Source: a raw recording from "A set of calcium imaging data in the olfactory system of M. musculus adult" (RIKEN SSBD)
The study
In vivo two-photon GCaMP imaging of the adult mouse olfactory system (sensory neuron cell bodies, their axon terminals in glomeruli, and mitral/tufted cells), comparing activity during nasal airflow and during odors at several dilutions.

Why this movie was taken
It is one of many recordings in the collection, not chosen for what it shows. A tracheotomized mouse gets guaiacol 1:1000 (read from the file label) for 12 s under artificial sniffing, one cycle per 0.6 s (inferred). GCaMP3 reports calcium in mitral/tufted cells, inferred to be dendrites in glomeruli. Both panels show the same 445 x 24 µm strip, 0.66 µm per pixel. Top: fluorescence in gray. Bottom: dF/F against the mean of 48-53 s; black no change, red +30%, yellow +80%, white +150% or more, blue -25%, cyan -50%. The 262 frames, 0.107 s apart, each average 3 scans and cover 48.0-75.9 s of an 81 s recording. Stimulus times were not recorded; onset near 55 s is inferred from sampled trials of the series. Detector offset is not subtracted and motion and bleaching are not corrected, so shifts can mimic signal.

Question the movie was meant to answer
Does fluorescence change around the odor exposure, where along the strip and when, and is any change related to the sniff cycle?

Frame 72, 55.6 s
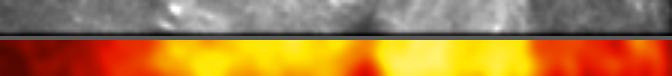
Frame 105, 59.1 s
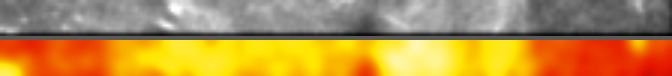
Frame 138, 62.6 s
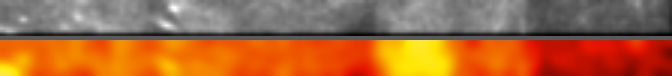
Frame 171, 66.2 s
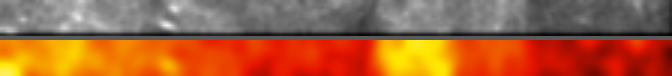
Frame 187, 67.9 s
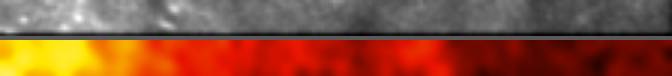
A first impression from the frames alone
A slow glomerular territory recruits late, builds while its neighbors adapt, and outlasts the odor. Seen: at 55.6 s this end is only at about +12-18% while the middle stretch is near +75%. It then holds near +55-58% as the other territories lose signal, overtakes the middle near 65 s, and halves only by about 70.0 s, over 2 s after the gap-side half collapses. The notes say the time course recurs in three repeat trials. Established: in other mice, glutamate input to some glomeruli builds over successive inhalations while it adapts in others. Inference: the cause could be low-affinity or slowly reached receptors, odor retained in mucus, a guaiacol metabolite made in the nose acting on a different receptor, or prolonged tuft depolarization. The metabolite idea would explain both the delay and the persistence. Slow axial drift into brighter processes is the main rival, but trial-to-trial repetition weakens it.

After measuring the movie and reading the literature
One glomerular region builds slowly and outlasts the odor
In four of four repeats from one imaged field, mitral/tufted-cell signal at one end of the strip rose late to guaiacol, grew while neighboring regions faded, and stayed high for seconds after they fell, pulsing increasingly late relative to a neighbor's sniff rhythm; the cause was not tested.

What could not be tested comes first: no other odor, dilution, mouse, sensory-axon recording, structural channel or drug was available, so the cause is open and the claim covers four trials of one field.

Within that, the observation is real in 4 of 4. At guaiacol onset most of the strip rises within a few frames while the left end lags: +18% at frame 72 in the main movie, the middle at +76%. The middle then falls from 0.91 to 0.57; the left end climbs from 0.53 to 0.68, peaks at 0.84 at 68.0 s and halves only at 71.2 s, against 67.8 s in the gap-side territory. Sniff-mean slopes are positive at the left end and negative in the middle in every trial.

Same-field repetition cannot exclude repeated stimulus-locked motion. The processes move at most about 0.1 um, but the left end's own pattern correlation drops to about 0.8 after the odor; I read this as changing brightness. Puncta brightness against immediate surroundings, chosen from the other trials, starts near zero and stays high after the odor in 4 of 4, while a right-end control peaks at once and is nearly gone. Neighbor glow cannot do that. Frame averaging and the baseline excerpt cannot give opposite slopes to regions of one frame.

Two results cut against a simple ramp. In trial 9 the puncta reach a plateau by 58-60 s, and their sniff lag does not grow. As the neighbors collapse, puncta step up more than at any earlier time in 2 of 4 trials, borderline in a third and not in trial 6; the whole left end shows no unusual step.

Sniff timing adds something the first reader missed. In air the left end pulses about 30 ms ahead of the middle. During the odor its lag grows from about 150 ms to 190-240 ms in 4 of 4 (puncta 3 of 4), and afterwards is near half a cycle, with weaker fits. At one sniff rate, growing delay and opposite-phase inhibition look alike.

I favor slowly building, slowly clearing sensory drive (about 0.5), with release from neighbor inhibition next (about 0.25), raised by the puncta steps. The nearest opened paper, PMC8059884, already describes facilitating and prolonged glomerular responses beside adapting ones; what is left is a guaiacol example with a growing sniff lag. Metabolite-driven input is reported for other odors, but on a far shorter scale, and I found nothing on guaiacol.

The source paper could not be opened. It is probably Iwata et al. 2017, whose Figure 5 or S5 may plot this region; that is inference from file labels and a citation.

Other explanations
1. Inhibition by strongly driven neighbors or inhalation-locked interneurons, fading as neighbors adapt (about 0.25). Needs: block of inhibition; not run. For: left rises as others fall; lag approaches half a cycle; puncta step up at neighbor collapse in 2 of 4 trials, borderline in a third. Against: no unusual step of the whole left end in 4 of 4, puncta step absent in trial 6. In PMC8578712 circuit blockade only modestly changed slow glutamate dynamics, which does not exclude inhibition acting on the dendrites themselves.

2. A nose-made guaiacol metabolite acting on another receptor (about 0.1). Needs: enzyme block or metabolite delivery; not run. For: metabolite-driven glomeruli have later, weakly sniff-modulated onset for other odors (PMC13684750). Against: delays there are about 50-200 ms with build-up over several inhalations, not about 10 s; nothing on guaiacol found.

3. Prolonged tuft depolarization or persistent discharge (about 0.08). Fits the tail (fitted decay 4.2-5.8 s against 0.45-0.77 s in the gap-side), not the late start.

4. Focus or lateral drift (about 0.03). Processes move at most about 0.1 um with pattern correlation at least 0.94. Against this: the left end's own apparent shift reaches -0.4 to +0.66 um and its pattern correlation falls to 0.79-0.83 just after the odor; I read this as changing brightness, but no structural channel proves it.

5. Neighbor glow, saturation or indicator kinetics as the whole cause (about 0.04). Glow cannot give the late puncta contrast; at most 0.5% of puncta pixels are at display maximum; the same indicator falls to half within about 1 s in the gap-side.

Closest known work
NEAREST, passages read: PMC8059884. Same: facilitating, adapting and prolonged glomerular responses, consistent across repeats, some returning slowly after offset; calcium follows glutamate; higher concentration recruits slowly rising responses in weakly responsive glomeruli. Differs: 2-8 s odors, other odorants. Left as new: only this guaiacol example in one field, with a sniff lag that grows during the exposure (4 of 4 left-end, 3 of 4 puncta), which I did not see in the passages read.

PMC13684750 (preprint, passages read): metabolite-driven glomeruli late and weakly sniff-modulated, also at mitral/tufted output; other odors, faster, awake mice.

PMC6768483 (passages read): some ventral lateral glomeruli respond only after odor delivery at 0.1%; sensory input, no build-up during odor seen in those passages.

PMC8578712 (passages read): sensory input mainly sets slow glutamate dynamics.

PMC3578271 and PMC4585128 (abstracts only): offset coding in juxtaglomerular cells; habituation reflecting reduced peripheral input. Matsumoto et al. 2009 on persistent mitral discharge: citation only.

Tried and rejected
Separate OFF response: for the whole left end rejected, as its level at 67.3-68.5 s matches the running ramp and its step at neighbor collapse is unremarkable in 4 of 4; for puncta NOT rejected, with steps beyond the null in 2 of 4 (overlapping null windows, so descriptive only).

Spillover as full cause: rejected by cross-trial puncta contrast. Display saturation: at most 0.5% of puncta pixels. Drift: not supported but not formally excluded. My earlier statement that puncta agree with the ramp and lag in all trials is narrowed: trial 9 does not.

Processing: 3-scan averaging (0.107 s per frame) blurs single-sniff shape and limits lag precision, but is the same for every region and cannot create opposite slopes. The dF/F baseline excerpt (48-53 s) and unsubtracted offset change amplitudes, not order; gray and color decoding agree. The 48-76 s excerpt hides full recovery. A single sniff rate cannot separate growing delay from antiphase inhibition.

